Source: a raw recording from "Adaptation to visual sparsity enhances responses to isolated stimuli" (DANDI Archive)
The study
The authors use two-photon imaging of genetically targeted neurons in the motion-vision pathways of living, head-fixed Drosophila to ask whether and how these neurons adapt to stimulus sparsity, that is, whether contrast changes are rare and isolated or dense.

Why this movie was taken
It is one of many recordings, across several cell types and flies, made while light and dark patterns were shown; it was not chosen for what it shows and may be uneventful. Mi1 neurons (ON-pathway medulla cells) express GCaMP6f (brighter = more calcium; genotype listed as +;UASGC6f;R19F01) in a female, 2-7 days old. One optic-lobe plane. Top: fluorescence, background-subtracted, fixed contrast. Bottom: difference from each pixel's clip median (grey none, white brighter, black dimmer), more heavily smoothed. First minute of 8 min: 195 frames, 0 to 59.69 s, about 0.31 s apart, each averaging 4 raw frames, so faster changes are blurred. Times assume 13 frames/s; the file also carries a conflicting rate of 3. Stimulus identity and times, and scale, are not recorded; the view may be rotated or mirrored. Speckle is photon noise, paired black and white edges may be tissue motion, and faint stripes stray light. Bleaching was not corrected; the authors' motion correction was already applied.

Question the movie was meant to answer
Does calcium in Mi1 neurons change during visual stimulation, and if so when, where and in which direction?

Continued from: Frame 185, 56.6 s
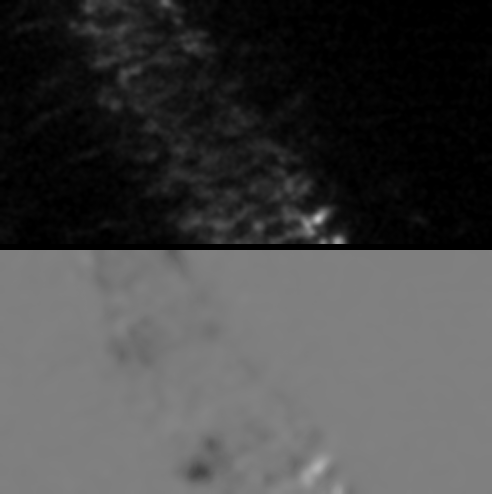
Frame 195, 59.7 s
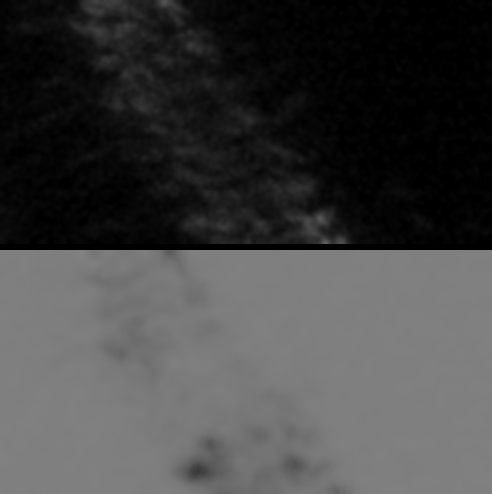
Mi1 columns clear the last of the sweep's calcium and return to quiet across the whole band. The late group's outermost opposite-edge arbors lose their remaining signal between 56.6 and 57.2 s and drop below median, so the drive to these last-recruited columns was also brief. From 57.2 to 59.7 s all columns stay at nearly constant lows, about a quarter below median in the middle and far entry edge and about 60% below in the entry-side cluster, and no new sweep begins.

These are close to the levels of the first quiet seconds, so they again fit rest below an activity-raised median, with no net bleaching to explain.

Over this minute, Mi1 calcium rose in two band-wide events and then in nine sweeps that alternated direction. In two other flies of this dataset, the Mi1 rises come at the same times in the recording wherever they overlap, while a Mi1 recording of a different length follows another schedule. Such shared timing makes an external, visual drive very likely, probably an ON pattern crossing visual space. Adaptation to sparsity cannot be judged without stimulus records.

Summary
Mi1 neurons repeat column by column across the medulla. From other work, L1 releases less inhibitory glutamate at brightening, which with parallel glutamate and GABA pathways makes Mi1 respond to ON (PMC6845231) and pass the signal to T4. GCaMP6f shows brief calcium rises on a changing local baseline. Two rises, peaking at 0.3 and 4.0 s, are shared across the band at once. Nine sweeps follow, beginning near 6.8, 12.0, 19.1, 24.6, 31.1, 36.6, 43.4, 48.9 and 55.7 s, alternately about 5.5 and 7 s apart. Their order alternates strictly: far end to late group for the first, third, fifth, seventh and ninth, late group to far end for the others. Each crosses the band in about 0.6-1.2 s and clears within about a second.

Between about 8 and 20 s the whole band sits on a plateau beneath the sweeps. The late group's entry-side cluster stays high until about 25 s and declines slowly afterwards. By 59.7 s the band is back near its level of the first quiet seconds.

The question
Yes, very probably. Mi1 calcium changes as brief increases: together along the band at 0.3 and 4.0 s, then travelling along it in alternating directions, for example 31.1-31.7 and 36.6-37.5 s. A prolonged increase covers the band from about 8 to 20 s and outlasts this in the late group. Decreases are mostly returns to rest; a small dip at the far end just ahead of the 36.6 s sweep could be inhibition. Mi1 neurons in another fly rise at the same times within about 0.3 s, a third fly agrees over the half minute that overlaps, and a Mi1 recording of different length follows another schedule. A shared external stimulus is therefore far likelier than spontaneous activity, though its identity is not recorded. An ON edge or bar moving back and forth fits best. Sparsity adaptation cannot be judged. The conflicting frame rate makes the seconds uncertain, but not the order.

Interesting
1. Alternating recruitment. Reversal along the same columns suggests retinotopic input from opposite directions, rather than fixed delays between cells. Confident of the reversal and of strict alternation in this minute. Test: map each arbor's receptive field and align activity to stimulus logs.

2. A long plateau beneath brief sweeps. The elevation could reflect sustained local luminance, repeated drive or a slow change in excitability; in other work Mi1 keeps a plateau during a maintained light step (PMC6845231). Another fly's baseline is also raised at about 9-14 s, which favours a stimulus or shared Mi1 property over drift in depth. The cluster's longer tail is seen only here. Test: repeat in darkness and under steady light, with a calcium-insensitive red marker and voltage imaging.

3. A dip ahead of some sweeps. Far-end calcium sinks to about 30% below median at 36.6-36.9 s, just before its own surge, and sags before its surge at 12.6 s, but not before every sweep. This could be a dark leading edge acting through L1, whose activation lowers Mi1 calcium (PMC6079023), lateral inhibition or lost tonic drive. Low confidence. Test: move bright and dark edges separately while imaging Mi1, with L1 output blocked; removing GluClα from Mi1 alone may not suffice, because it leaves ON responses intact (PMC6845231).

